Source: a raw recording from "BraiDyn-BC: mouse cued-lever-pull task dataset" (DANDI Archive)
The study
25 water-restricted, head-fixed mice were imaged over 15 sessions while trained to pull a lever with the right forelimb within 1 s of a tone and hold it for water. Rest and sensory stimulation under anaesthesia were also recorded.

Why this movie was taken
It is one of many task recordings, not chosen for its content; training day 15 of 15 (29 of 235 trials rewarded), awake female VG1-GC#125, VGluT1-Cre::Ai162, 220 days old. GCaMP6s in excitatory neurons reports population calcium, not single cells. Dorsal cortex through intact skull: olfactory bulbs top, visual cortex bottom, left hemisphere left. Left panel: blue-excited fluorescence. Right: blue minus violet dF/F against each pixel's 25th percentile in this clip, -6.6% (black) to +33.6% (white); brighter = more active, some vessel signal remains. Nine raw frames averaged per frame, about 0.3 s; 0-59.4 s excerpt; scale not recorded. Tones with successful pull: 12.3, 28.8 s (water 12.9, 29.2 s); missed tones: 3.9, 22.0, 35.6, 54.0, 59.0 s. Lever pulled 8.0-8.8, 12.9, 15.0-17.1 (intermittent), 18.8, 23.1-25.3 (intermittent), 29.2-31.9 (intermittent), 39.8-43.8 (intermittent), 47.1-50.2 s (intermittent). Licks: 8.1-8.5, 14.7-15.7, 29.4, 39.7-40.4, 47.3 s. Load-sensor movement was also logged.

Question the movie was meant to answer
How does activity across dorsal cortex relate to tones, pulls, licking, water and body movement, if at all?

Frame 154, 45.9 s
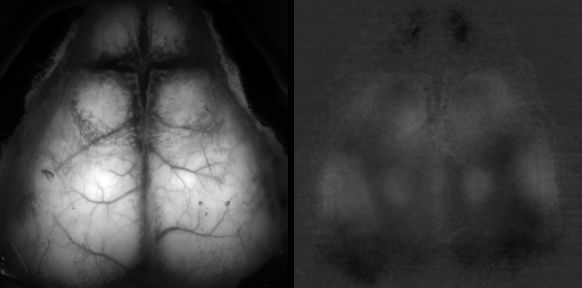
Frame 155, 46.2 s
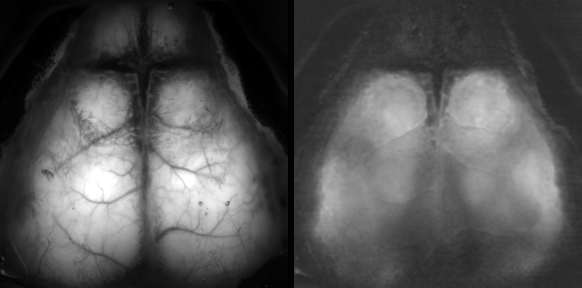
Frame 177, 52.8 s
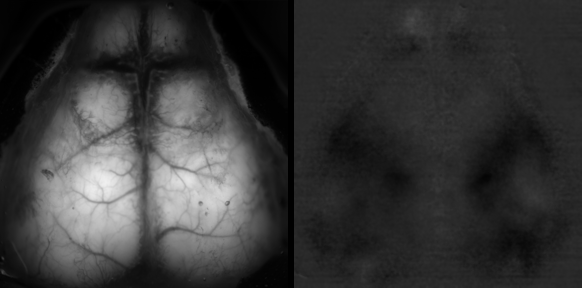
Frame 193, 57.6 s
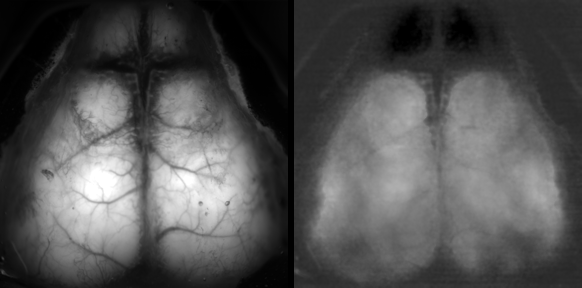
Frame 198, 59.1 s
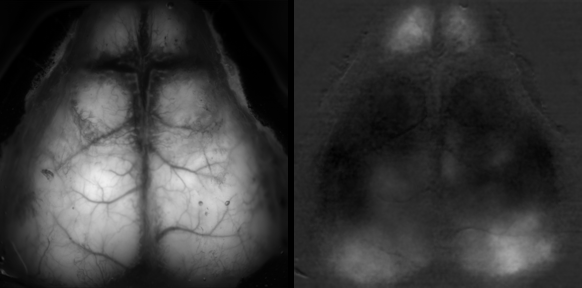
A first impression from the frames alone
The central somatosensory foci switch off as compact mirror-image holes while frontal and face-related cortex fires. At 52.2-52.5 s frontal and far-lateral cortex is active, yet two small central spots are darker than their surroundings, and they persist at 52.8 s. They lie about where the central foci brighten at 45.9 and 50.7 s, so the same patches can be driven either way. The load sensor is low. Guess: active suppression or loss of tonic limb input during stillness, or a refractory or haemodynamic after-effect of the 47-51 s movement. Broader central lows at 20.1, 27.0 and 37.2 s beneath frontal activity look related.

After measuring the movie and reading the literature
Mirror-image dark spots in quiet limb-area cortex
In one mouse, a burst of activity over much of the brain's surface largely left out two small matching patches of probable limb-sensing cortex, which looked like a pair of dark holes soon after the mouse stopped moving; similar dark pairs appear in a few other quiet moments and in one other mouse.

The cause could not be tested: there was no paw video, sensory map, inhibitory recording or measured violet movie. What is seen is this. In one event, frames 174-177, two compact mirror-image patches are darker than their surroundings while frontal and far-lateral cortex lights up. They coincide with the central foci that brighten in movement. At 52.2 s they are 4.6 and 4.4 points below their rings, and only 1 of 80 control mirror pairs ever dips deeper. Image movement is under 0.2 px in these frames, the dip is in the blue channel, and reconstructed violet has no matching dip.

'Switch off' is misleading. The patches were at their quiet level by 51.6 s and rose by about 6 points in the burst, while frontal cortex rose by about 20. They were under-recruited from a low start. It is rare: 1 of 15 frontal peaks in this movie.

Clear paired holes recur in 2 of 5 other movies: another day of the same mouse and a second mouse. Those come with mild frontal and partly retrosplenial activity; under strong bursts only shallower dips recur. Three movies show weak or no holes.

I favour low limb- or trunk-related drive in quiet, at about 55%. A dip accompanied 4 of 17 frontal peaks at low load and 1 of 51 others. Contrast follows the load sensor in 6 of 6 movies, and was higher in the pull than in the gap in 65 of 72 gaps. Against this, 7-24% of control pairs follow load as well, the foci were selected partly for this behaviour, contrast was negative in only 38 of 72 gaps, and only 4 of 9 hole frames in the best repeat lie in low-load bins. So quiet is a favourable condition, not a sufficient or proven one. Hindlimb or trunk identity is inferred from position.

An after-effect of movement is weaker but open: stronger activation was followed by shallower troughs, yet low-load contrast in this movie is lower after movement. Active suppression lacks consistent support across movies, but a linear model underpredicts the left hole.

Averaging and smoothing cannot make paired spots, though they blur timing; subtraction adds about 1 point on the left. The nearest paper opened, PMC9671502, reports pre-pull negative phases and informative limb cortex. What remains is the compact bilateral shape, in 3 movies from 2 mice.

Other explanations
Active patch-specific suppression (about 17%; untested). For: left dip exceeds the linear model; sharp edges; at low load, contrast against frontal activity is -0.27 in two movies, the two with the clear repeats. Against: it is -0.05 in the main movie and +0.19 to +0.27 in three; the centre rises with the burst at 52.2 s; centre and frontal activity correlate positively at low load (0.36-0.89).

Neural after-effect of the preceding movement (about 17%). For: in the main movie low-load bins after load >=1 have contrast -0.63 v +0.32 otherwise; contrast autocorrelation turns negative at 1.8-3.6 s in four movies including this one (to -0.38 in rec_16130810). Against: four other movies show no such lowering (rec_16130784, rec_16130792, rec_16130798, rec_16130674; small samples, and rec_16130810 has no comparison bins); stronger prior activation went with shallower troughs (rho +0.26, p 0.026, 72 gaps; no scaling in this movie, -0.25, p 0.59); no paired hole at 11.7 s after the stronger 8-9 s activation.

Haemodynamic residue (about 8%). Against: present in blue, no matching violet dip, percent-level change in 0.3 s. For: violet is only reconstructed from 8-bit panels, and correction is 1:1 subtraction rather than the authors' regression; left violet contrast of about +1.2 does enlarge the corrected left dip.

Motion, clipping or display artefact (about 3%).

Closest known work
PMC9671502 is nearest (opened in passages): self-initiated lever pulls, wide-field calcium. Reports a negative phase from about 5 s before rewarded pulls after lockout, inhibition of motor cortex, fewer body movements before a pull, limb somatosensory cortex generally most informative, large slow oscillations in limb cortex. Same: limb-area highs and lows around pulls, with quiet. Differs, and left as new: the compact bilateral shape, seen as a hole inside wider activity. No such description was found in the passages read.
PMC11136495 (opened in passages): movement/arousal-correlated neurons concentrate in M1 and upper/lower limb S1. Differs: no wide-field hole described in the passages read.
PMC10120783 (opened in passages): S1 most active in steady walking, cortex drops below rest at motorised stopping. Differs: widespread, locomotion.
PMC9876570 (abstract only): deactivation around awake ripples, mainly retrosplenial. A lead only.
PMC6474656 (abstract only): negative BOLD in non-moved limb areas in humans. A distant analogue.

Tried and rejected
Refractory scaling with prior activation: pooled correlation in the wrong direction, but the negative autocorrelation lobe and the main movie's own post-movement lows keep an after-effect alive. Frontal activity as the cause: sign inconsistent across movies. Treating 20.1, 27.0 and 37.2 s as the same event: frames 67 and 92 only just pass -1 bilaterally and 125 is broad. Specificity of the load correlation to the foci: not shown, 7-24% of control pairs match it. Null of mirror pairs: paramedian pairs at frame 29 beside the midline vessel dip as deeply. My first saturation mask left few pixels; replaced by the per-frame check in a check. A binomial p for 65 of 72 is not used, because gaps are not independent and the foci were selected.

Processing: 0.3 s averaging and 1 px smoothing cannot make paired spots 14 px or more across, but they hide when the dip starts and its order relative to the burst. Blue-minus-violet subtraction enlarges the left corrected dip by about 1 point; blue alone still shows it. The per-clip 25th-percentile zero means 'low' is only relative to this minute. A 59.4 s excerpt of a 30 min session limits every count. Skull projection blurs edges and sums depth.

